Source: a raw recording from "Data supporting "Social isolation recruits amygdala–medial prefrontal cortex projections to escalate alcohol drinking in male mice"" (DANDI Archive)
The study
The authors image neurons of the basolateral amygdala or medial prefrontal cortex in male mice, before or during social isolation, in a cued drinking task and a resident-intruder task. They ask how isolation and the amygdala-prefrontal pathway affect alcohol drinking and neural responses to alcohol and social contact.

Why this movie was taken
It is one of a set of resident-intruder recordings made before and after 14 days of isolation, with or without optogenetic stimulation of amygdala axon terminals. Here mouse M2-2 (C57BL/6J, freely moving in its home cage) is filmed after isolation, on a day without stimulation. An unfamiliar juvenile was added roughly 30 s before the clip and is present throughout; contact times are not stored. Prelimbic cortex is imaged by one-photon miniscope through a GRIN lens; GCaMP7f brightens when a neuron is active. Left: background-filtered fluorescence. Right: each pixel minus its 25th percentile in the clip (a difference, not dF/F). There are 200 frames over 59.7 s, about 0.3 s apart, each averaging 3 raw frames. Contrast is fixed; no motion or bleaching correction was added. Scale is not recorded; the picture may be rotated or mirrored. The clip was not chosen for its content.

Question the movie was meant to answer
Which prefrontal neurons change activity while a juvenile is present after isolation, when, and how strongly?

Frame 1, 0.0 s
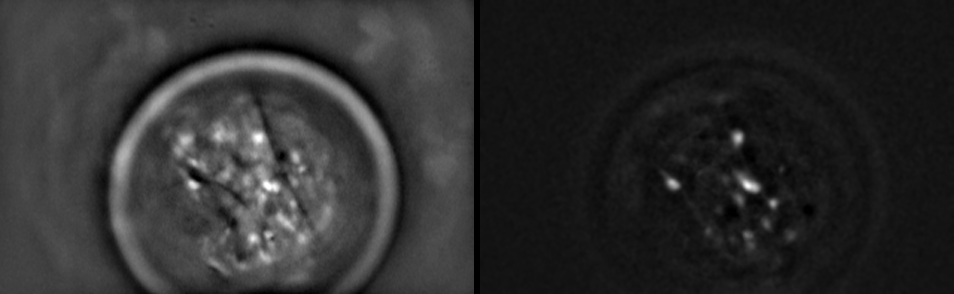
Prelimbic neurons here are seen through a GRIN lens, with blood vessels crossing the tissue as dark branching lines because haemoglobin absorbs light. The prelimbic network is a mix of mostly excitatory pyramidal cells and local inhibitory interneurons. It receives input from the amygdala, thalamus and hippocampus, and helps match behaviour to social and motivational context. When a neuron fires, calcium enters through voltage-gated channels and GCaMP7f brightens within a fraction of a second, then fades over roughly a second as calcium is cleared, so a burst outlasts its spikes. The experiment asks which of these cells respond to a juvenile intruder after 14 days of isolation, without driving the amygdala axons.

The network is already sparsely active as the clip opens. Three sites are well above their own low level: one soma beside the long vessel, one beside the branching vessel, and an elongated central source that is probably two touching cells or a soma with its proximal dendrite. Roughly half a dozen weaker cells are also raised, while most of the tissue stays near baseline. A few dark spots mark places dimmer than their usual level, perhaps cells that become active later, though filtering or tissue shift could also cause them. The juvenile is already present, but one frame cannot tie this firing to contact.

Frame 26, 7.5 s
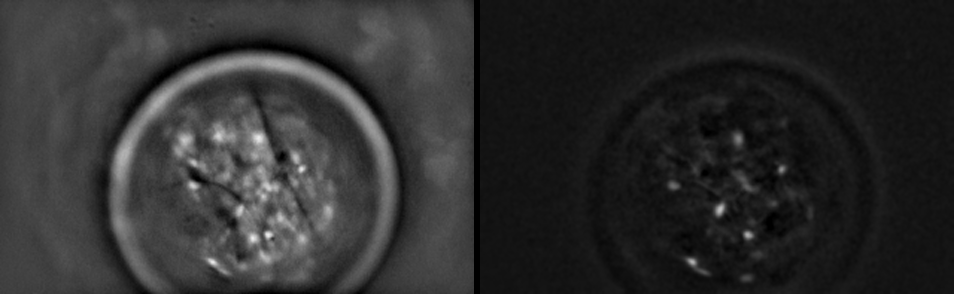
The active set is turning over rather than the whole network rising: the neurons that led at the start quieten as others take their place. The central elongated source fades most, and the somata beside the long and branching vessels also dim, but over several seconds. That is slower than GCaMP7f should decay after a single burst, so these cells probably kept firing at a falling rate, or were clearing a large calcium load.

Meanwhile a lower soma brightens by 2.4 s and stays high, an elongated source at the lower edge emerges around 3.6 s and persists, and a small cell across the long vessel stays raised. Their persistence suggests repeated firing. Another neuron near the branching vessel's far end switches on abruptly between 6.3 and 7.5 s, as expected for a burst. A broad glow from 2.4 s, gone by 7.5 s, may be out-of-focus cells or neuropil, though tissue movement could contribute. Staggered onsets argue against one shared drive, and none can be tied to contact.

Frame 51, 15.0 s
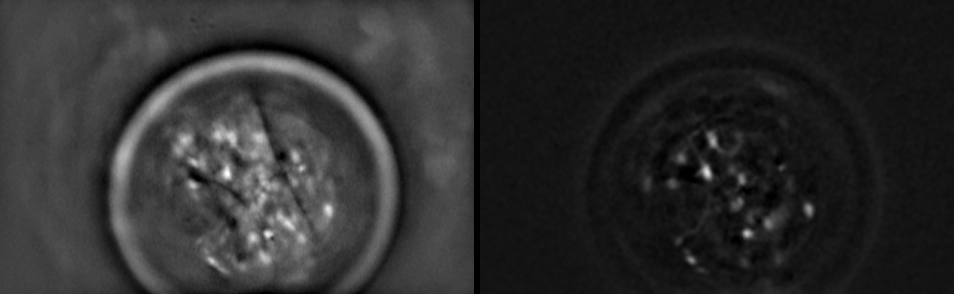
Activity keeps passing between small groups of prelimbic neurons. The cell beside the branching vessel's far end, newly active at 7.5 s, halves by 9.9 s and is back near its low level by about 13 s, fitting a brief burst followed by calcium clearance. A neuron near the lens edge, across the long vessel, switches on by about 7.5 s and climbs for more than four seconds to a peak near 12.0 s, so calcium is probably building through repeated firing; it is still raised at 15.0 s. A thin process leads from it toward a second source that peaks near 11.4 s; this could be its dendrite or a neighbouring cell.

An elongated lower neuron follows, switching on at about 12.5 s and peaking within a second, near 13.2 s, then dimming by nearly 40% by 15.0 s, as expected for one burst. By 15.0 s several cells near the branching vessel brighten almost together, the strongest having begun by about 13 s, which suggests shared input or local excitation. The accompanying ring and dark patches suggest tissue movement, but the strongest cell also brightens in the filtered fluorescence, supporting real firing. Whether contact triggered this cannot be told.

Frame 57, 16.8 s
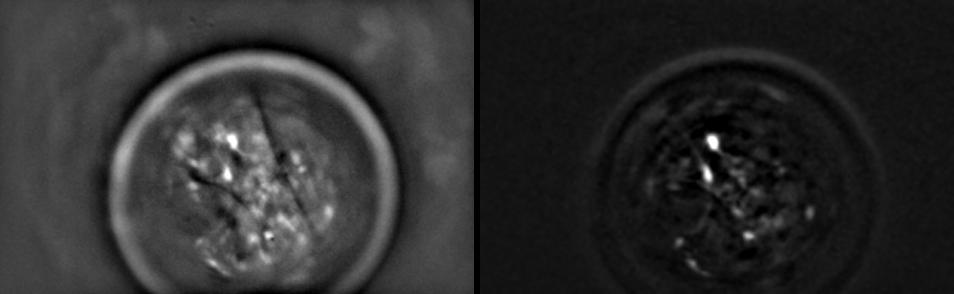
Activity now concentrates in two neurons near the branching vessel, while much of the group that rose with them at 15.0 s falls away. The upper soma, only moderately raised at 15.0 s, climbs steadily to about 16.2 s and stays high. Its rise of over a second outlasts GCaMP7f's response to one spike, so calcium is probably building up through a sustained train. The lower soma, already active, brightens more modestly and remains high. Both also stand out in the filtered fluorescence, supporting real firing. A thin process is visible from each soma, probably a dendrite.

Two weaker cells beside them fade, as does the neuron near the lens edge, suggesting their firing has slowed. Local inhibition could produce this selectivity, but so could separate inputs. Between 15.6 and 16.2 s the lens rim and fine tissue pattern shift, so the new mottling, and some of the dimming, may reflect movement. The mouse may have moved then, but contact remains unknown.

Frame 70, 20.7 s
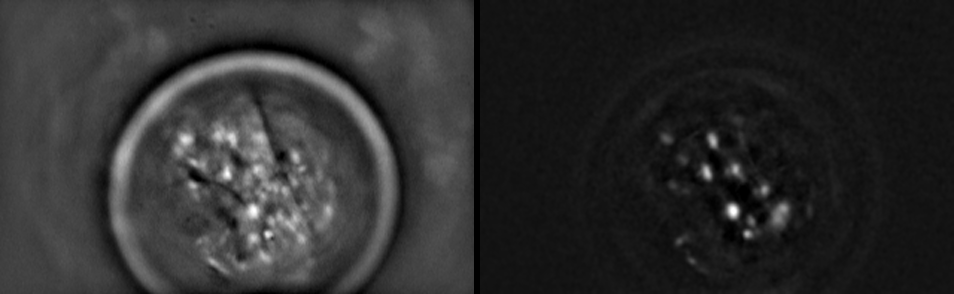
Firing spreads from the two dominant neurons to a wider set, recruited in steps. Both somata near the branching vessel decline gradually but are still raised at 20.7 s; this is slower than GCaMP7f decay after one burst, so their spike trains are probably thinning rather than stopping. Meanwhile two sources between them and the long vessel rise together from about 17.5 s, peak near 19.2 s and have already lost about 30% by 20.7 s, which fits short bursts with close onsets and hints at shared input. A lower central neuron, weakly raised since about 15 s and low again at 19.5 s, jumps within a second to be the strongest by 20.7 s, with matching filtered fluorescence, as expected for a fresh burst. A broader patch beside it also grows, perhaps several cells or defocused tissue.

The mottling clears by 18.0 s while weaker cells reappear from 17.4 s, so movement probably exaggerated the earlier narrowing to two cells. One small cell on the far side of the branching vessel, however, switches on within half a second at about 17.4 s and stays raised afterwards, favouring real firing. The steps as a whole could reflect local excitation or separate inputs. Contact remains unknown.

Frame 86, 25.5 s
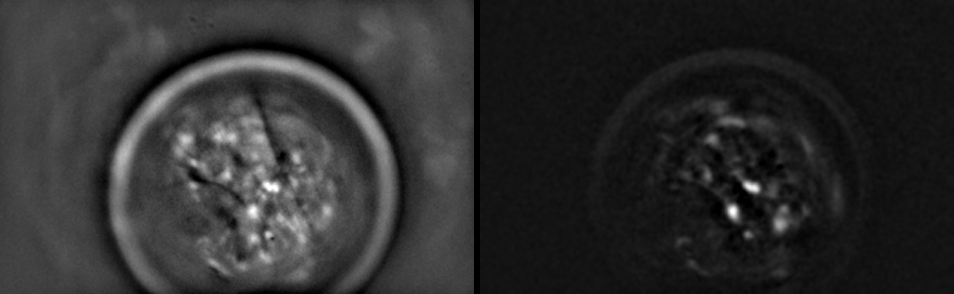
The lower central neuron fires in two separate bouts, while most of the set recruited by 20.7 s winds down. Its GCaMP7f signal falls from 21.0 s and has halved by about 22.8 s, which supports reading the 20.7 s rise as a brief burst. Before calcium has fully cleared it jumps again at 23.4 s, exceeds its earlier level by 23.7 s, holds to about 24.9 s and starts to ease by 25.5 s, so this second bout was probably a stronger or longer spike train. The two somata near the branching vessel and the two sources beside them fade gradually meanwhile, as expected if firing thins.

An elongated central source begins to rise at about 24.3 s and becomes intense by 25.5 s. Its two lobes suggest neighbouring cells firing together, possibly including the source active at the opening. Both it and the lower neuron also brighten in the filtered fluorescence, supporting real firing. The arcs and mottling from 24.0 s, however, suggest tissue movement, so weaker changes then are uncertain. The broad patch grows steadily by about half, favouring sustained or building activity. A link to contact cannot be tested.

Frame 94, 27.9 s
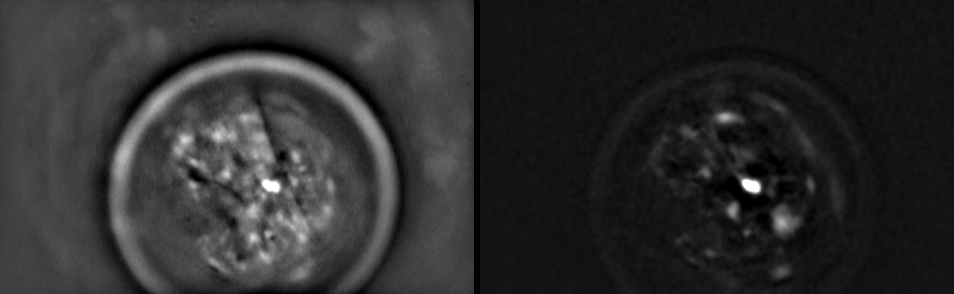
The central source now dominates the prelimbic field: it climbs from 25.5 s to about 27.5 s and stays intense through 27.9 s, so calcium is probably building during a sustained, high-rate spike train. Both panels show the rise, which is far larger than the movement-related changes. Its two lobes brighten together, fitting either two cells with shared input or one soma with a thick dendrite; a thin process leading away is probably a dendrite. The display saturates at the core, but the unsaturated flanks nearly double from 25.5 s before levelling off. The dark surround deepens with the source and probably comes from background filtering, not silenced neighbours.

The lower central neuron fades steadily, as expected when its second bout ends and calcium clears. The broad patch remains active and strengthens somewhat. Near the lens edge across the long vessel, another cell rises briefly at 26.7 to 27.3 s, fitting a small burst. A compact source beside the long vessel's upper end nearly doubles between 26.4 and 27.3 s and persists as the mottling clears, supporting real activity there, although the nearby arcs remain suspect.

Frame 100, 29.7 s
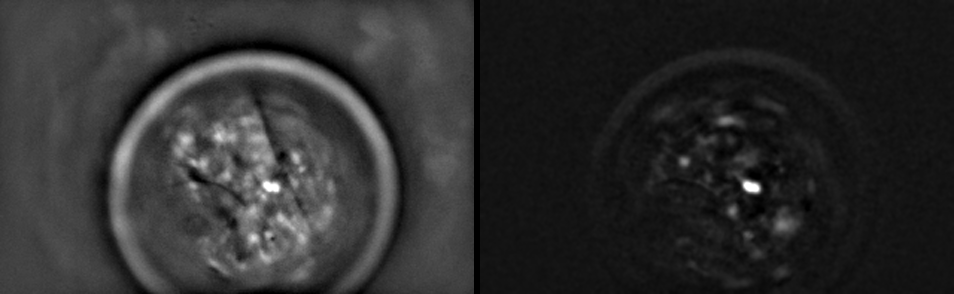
The central source passes its calcium peak here but probably keeps firing at a falling rate. It stays saturated throughout, yet its saturated core shrinks after about 28.2 s by nearly a third, its two lobes become easier to separate in the filtered fluorescence, and its dark surround becomes shallower. Its unsaturated flanks dim by about a quarter over these two seconds; cells that fired abrupt bursts earlier in the clip lost closer to 40% in that time, so the spike train is more likely thinning than stopped, though slow clearance of a large calcium load could look similar. The surround easing along with the source supports the earlier view that it is a filtering effect rather than inhibition of neighbours.

A small soma above the branching vessel appears at 28.5 s, becomes distinct by 29.1 s and then holds, suggesting a modest new spike train. Meanwhile the lower central neuron and the broad patch both fade, probably as their firing thins and calcium clears.

The compact source by the long vessel's upper end also dims and flattens, but the rim and vessel outlines shift from about 28.8 to 29.1 s, so movement may contribute to that change and to the fresh mottling. The small soma began rising before this shift, which favours real activity.

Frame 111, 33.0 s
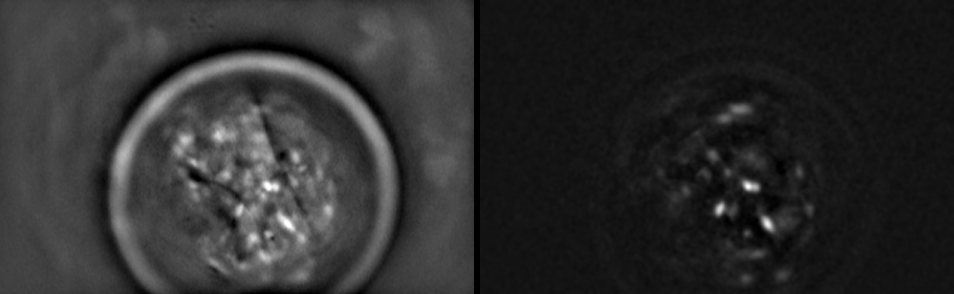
Firing passes from the central source to two prelimbic neurons that switch on almost together, and both sites have been active before. One, just beside the lower central neuron, is the cell at the branching vessel's far end that burst at 7.5 s; the other, elongated and at the edge of the broad patch, is the neuron that burst near 13.2 s. Both begin at 32.4 s and are bright by 33.0 s in both panels, as expected for fresh bursts. They fired seconds apart earlier but within a single frame of each other now, so they are not locked together; shared input on this occasion is likely, though coincidence is possible. The elongated shape may be a soma with a proximal dendrite.

The central source dims gradually, and its lobes separate by 33.0 s. Its spike train is probably thinning, with slow clearance of a large calcium load contributing. The broad patch weakens by 32.4 s, and the small soma above the branching vessel fades by 31.2 s, so its activity was brief. The lower soma active in the first seconds fires again near 30.6 s and then fades.

A second source emerges by 31.8 s near the long vessel's upper end and strengthens. It persists while the lens rim signal comes and goes with movement, favouring real activity, although the arcs there keep this uncertain.

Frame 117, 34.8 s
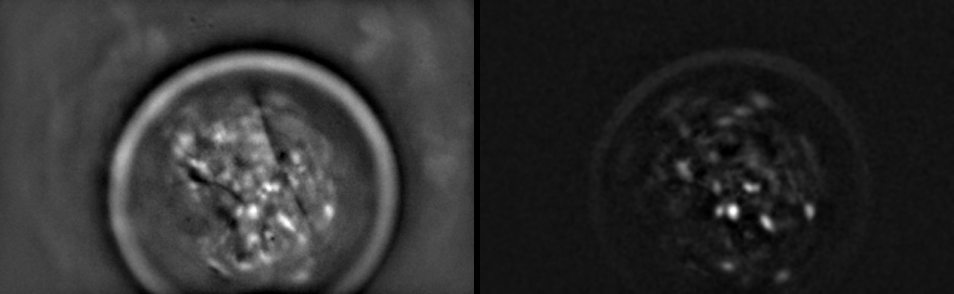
The lower central neuron starts a third bout as its immediate neighbour winds down. It is faint at 33.0 s, climbs through 33.6 and 33.9 s, and stays near maximum from 34.2 s. A rise of about a second followed by a plateau fits a spike train rather than one spike. The neighbour dims in step, but both stay distinct in place, so this is a change in two cells, not one shifting. Their overlap argues against strictly shared drive; whether one influences the other cannot be told.

The elongated neuron peaks around 33.3 to 33.6 s and then fades, as expected for a brief burst, while the central source keeps declining and the broad patch nearly disappears. Across the long vessel, the neuron near the lens edge that was strong around 12 s brightens progressively again and is distinct in both panels by 34.8 s. Its rise is as slow as the first, so calcium is again probably building through repeated firing.

From 34.2 s the lens rim and arcs return, so tissue movement makes the new patch near the branching vessel and the weakening upper sources uncertain.

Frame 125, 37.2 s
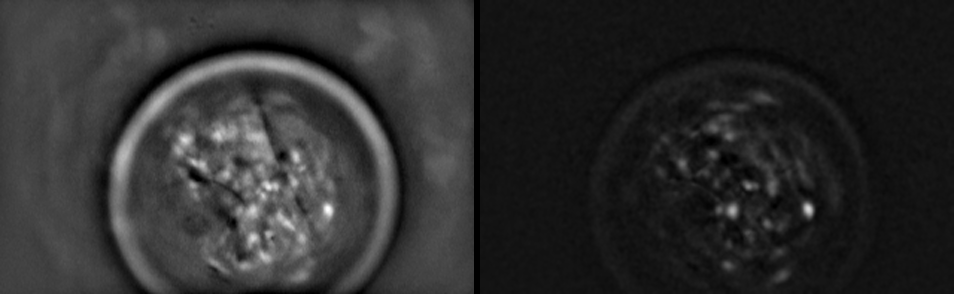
The lead passes from the lower central neuron to the neuron near the lens edge, across the long vessel. That cell keeps brightening in both panels to a peak near 36.6 s and stays intense through 37.2 s, so it probably sustains a spike train. The lower central neuron dims from about 35.4 s, as expected when its third bout thins. The elongated neuron and central source also continue to wind down.

Two somata between the vessels peak within a second of each other but do not start together. The lower one has been modestly raised since about 33 s and peaks near 35.7 s, while the upper one is near its low level at 34.5 s and climbs to about 36.3 s. A source beside the central one, toward the long vessel, becomes distinct in the same window and outlasts them. Overlapping peaks suggest partly shared input or local excitation, though the mottling clearing by 35.7 s may sharpen them. The patch near the branching vessel, doubtful at 34.8 s, persists while the tissue is steadier, which favours real activity.

The arcs return by 36.9 s, so movement may add to the fading of the two somata. Contact remains unknown.

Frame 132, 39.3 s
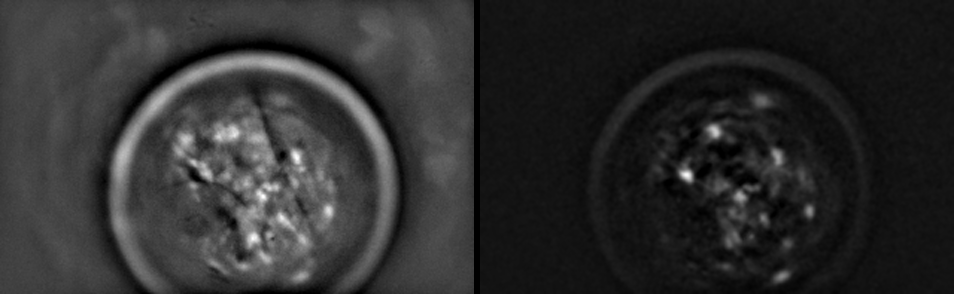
Activity moves from the lower and far-side cells to two somata near the branching vessel. The soma beside that vessel is only a weak, smeared source at 37.8 s, is compact and bright by 38.4 s, and then climbs further. This fits a fresh burst that continues as a spike train. The soma above it was already raised, having begun near 36.3 s, and builds more gradually, so the two overlap without starting together. Both are bright in the filtered fluorescence too. Neither sits at the position of the pair that led at 16.8 s, so a different set of cells in the same neighbourhood is probably being engaged.

Meanwhile the neuron near the lens edge dims steadily and the lower central neuron fades into its surroundings, probably as their firing thins and calcium clears. A neuron beside the long vessel's lower end strengthens and becomes compact by 39.3 s, suggesting recruitment.

A source just below the old central one begins near 38 s and is clear by 38.7 s, but the lens rim brightens and mottling returns by 39.3 s, so movement may contribute to both of these later changes. Contact remains unknown.

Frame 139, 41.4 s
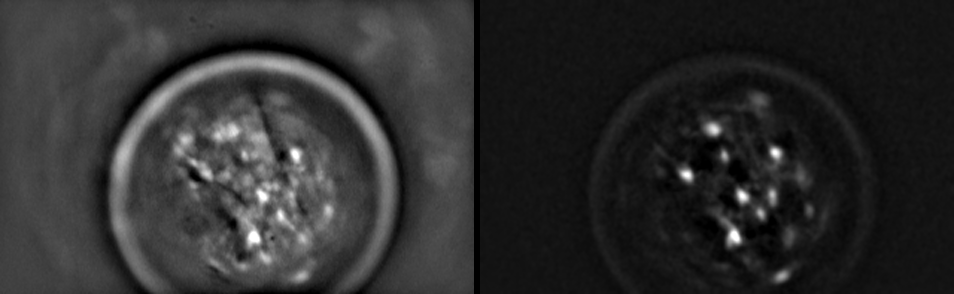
Prelimbic activity broadens into a distributed ensemble: new neurons join while the two somata near the branching vessel stay bright, so those two probably keep firing. A lower neuron, diffuse at 39.3 s, climbs to near maximum by 41.1 s, and a tapering process from it is probably a dendrite. It lies clearly below the lower central neuron, whose own signal falls to baseline in these seconds, so it is a different cell. The neuron beside the long vessel's lower end also builds over about two seconds, fitting an ongoing spike train.

Recruitment then spreads inward. Of two small sources toward the long vessel, one strengthens by 40.2 s and the other by 40.8 s, when a small soma between the vessels also becomes distinct. The source just below the old central one brightens most from 40.8 to 41.4 s, while the central source that dominated near 27 s stays low and the neuron near the lens edge keeps fading.

These overlapping but staggered rises suggest partly shared input or local excitation. Mottling clears between 40.2 and 40.8 s, so steadier tissue probably sharpens the apparent onsets, but several cells keep rising afterwards, favouring real activity.

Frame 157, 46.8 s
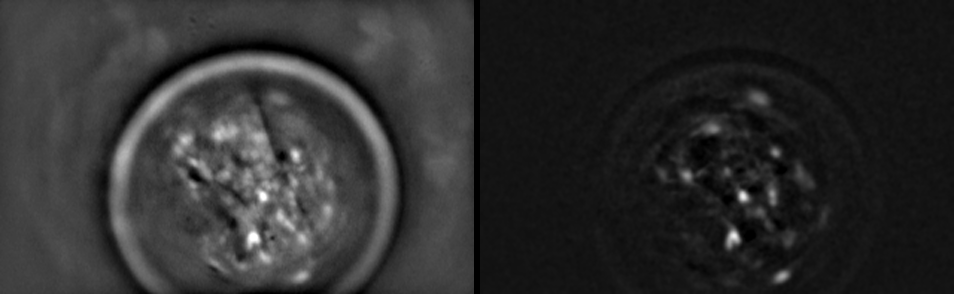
The distributed ensemble winds down in sequence rather than switching off together. The source just below the old central one and the lower neuron peak around 43 to 44 s, then dim over several seconds but remain the strongest of this group. That is slower than GCaMP7f decay after one burst, so their spike trains are probably thinning. A process from each stands out near the peak, probably a dendrite filling with calcium.

The small soma between the vessels fades first and is weak by 44.1 s. The upper soma by the branching vessel declines steadily, while the lower soma and the neuron beside the long vessel's lower end hold until about 44 s before fading. The paired sources toward the long vessel outlast many of these.

Against this decline, the broad source near the long vessel's upper end strengthens by 43.2 s and persists. A lower-edge source on the long vessel's side, distinct from the one active in the first seconds, rises to about 44 s and fades only slowly, which argues against simple loss of focus. The rim shifts from 45.0 s and mottling returns by 46.8 s, so movement may exaggerate the late dimming. Contact remains unknown.

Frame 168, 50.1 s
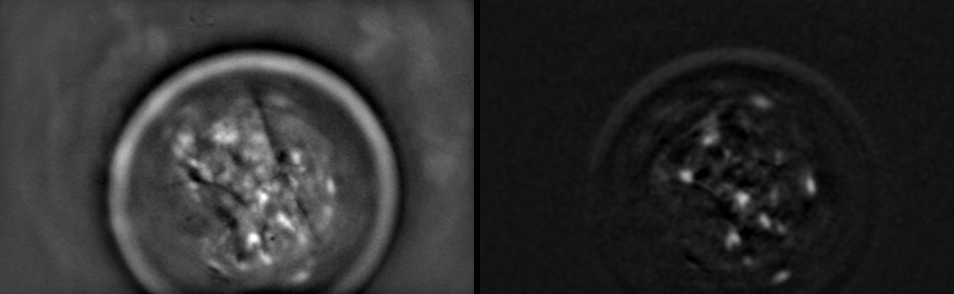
The prelimbic ensemble is being replaced rather than falling silent: as older participants fade, other neurons fire at separate sites. An elongated neuron below the centre is faint at 46.8 s and near maximum by 47.4 to 48.0 s, then declines over about two seconds, fitting a burst whose firing thins. It sits exactly where neurons burst near 13.2 and 33.3 s, and all three events rise in about a second and halve in 2.7 s, so the same cell probably fires a stereotyped burst again. A small companion beside the bright source just below the old central one appears with it, hinting at shared input.

The lower soma by the branching vessel then strengthens by 48.9 s and holds, so it probably resumes a spike train after its earlier decline. Across the long vessel, a second cell near the lens edge, apart from the one that led at 37 s, becomes bright and compact at 50.1 s. Both panels show this, favouring a new burst, although the rim shifts then.

The neuron beside the long vessel's lower end, the paired sources and the lower neuron fade. Mottling comes and goes, so the changing shape of the patch above the branching vessel remains uncertain, as does any link to contact.

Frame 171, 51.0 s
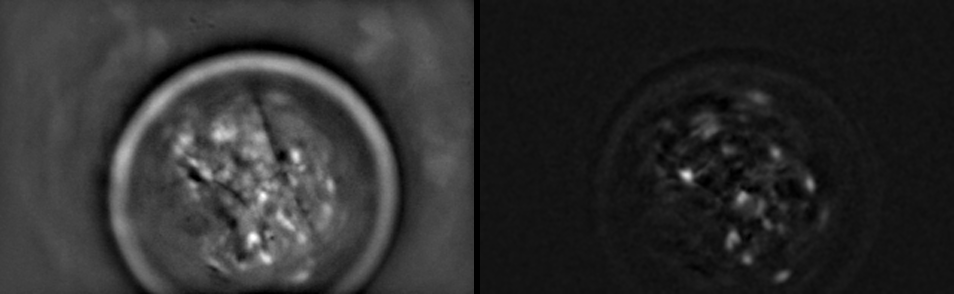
The prelimbic network keeps trading members, with little change in overall activity over this second. The lower soma by the branching vessel strengthens somewhat, which supports the earlier reading of a resumed spike train. A thin process angled away from it becomes clearer by 50.7 s, perhaps a dendrite, but mottling returns then.

The neuron beside the long vessel's lower end, which had been fading since the 41 to 44 s ensemble, climbs from faint at 50.1 s to distinct at 51.0 s, so it probably begins another bout. A small neuron beside the lower neuron also rises modestly by 50.4 s and holds. Both stay raised as the tissue shifts, favouring real firing.

The second cell near the lens edge eases after 50.1 s, consistent with a short burst, while the source just below the old central one and the elongated neuron dim as their firing probably thins. The patch above the branching vessel loses its compact bright end just as the rim shifts, so that apparent soma was probably partly movement.

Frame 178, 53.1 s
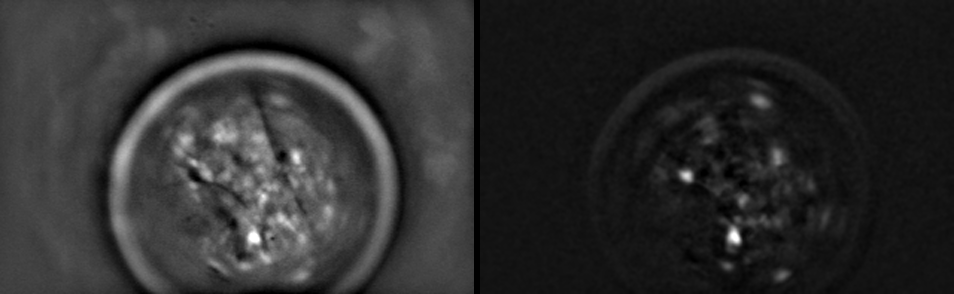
The lower neuron that peaked near 44 s starts another bout, taking the lead alongside the lower soma by the branching vessel. Its calcium signal had fallen to about half by 51.0 s; it brightens slightly by 51.6 s, is intense by 52.2 s and holds through 53.1 s in both panels, which fits a sustained spike train. A thin process from it becomes visible from 52.5 s, perhaps a dendrite. The dimmer lobe just beneath it may be a neighbouring cell that is not equally engaged.

The soma by the branching vessel stays bright and eases only slightly by 53.1 s, so it probably keeps firing. Its angled process vanishes by 52.2 s as the mottling clears, so that was more likely movement than a dendrite.

The neuron beside the long vessel's lower end continues its new climb to about 52.2 s, then eases. The second cell near the lens edge fades, suggesting a short bout, and the source just below the old central one keeps declining. The rim shifts between 51.6 and 52.2 s, so movement may sharpen these changes. Contact remains unknown.

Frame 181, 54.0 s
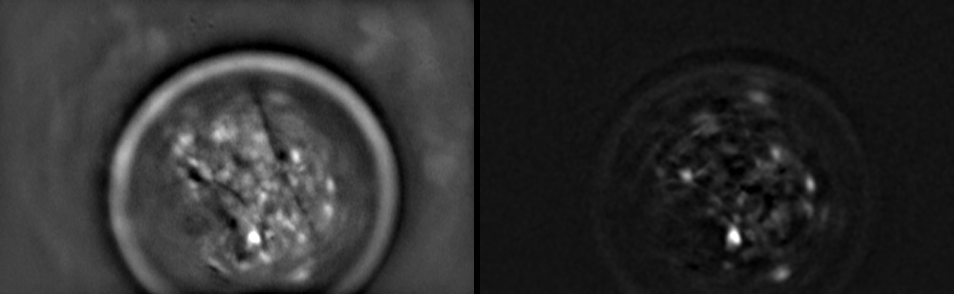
The lower neuron keeps its lead while its partner by the branching vessel winds down. The lower neuron stays near maximum throughout, and its unsaturated flanks do not fall either, so its spike train is probably continuing. The lower soma by the branching vessel dims progressively, starting before the tissue shifts, which favours thinning firing over movement alone. The lower-edge source on the long vessel's side holds, suggesting ongoing activity there.

Across the long vessel, the second cell near the lens edge rises from faint at 53.4 s to distinct at 53.7 s and stronger at 54.0 s. Both panels show it, as expected for a fresh burst, and it sits where the cell burst at 50.1 s. The rim shifts at 53.7 s, however, so movement may sharpen that onset and exaggerate the fading of sources near the long vessel's upper end. Just beside it, the lens-edge neuron that led at 37 s is also climbing, more smoothly across the whole second, which favours the start of another slow bout. The angled streak beside the branching-vessel soma returns with the mottling, further evidence against a dendrite. Contact remains unknown.

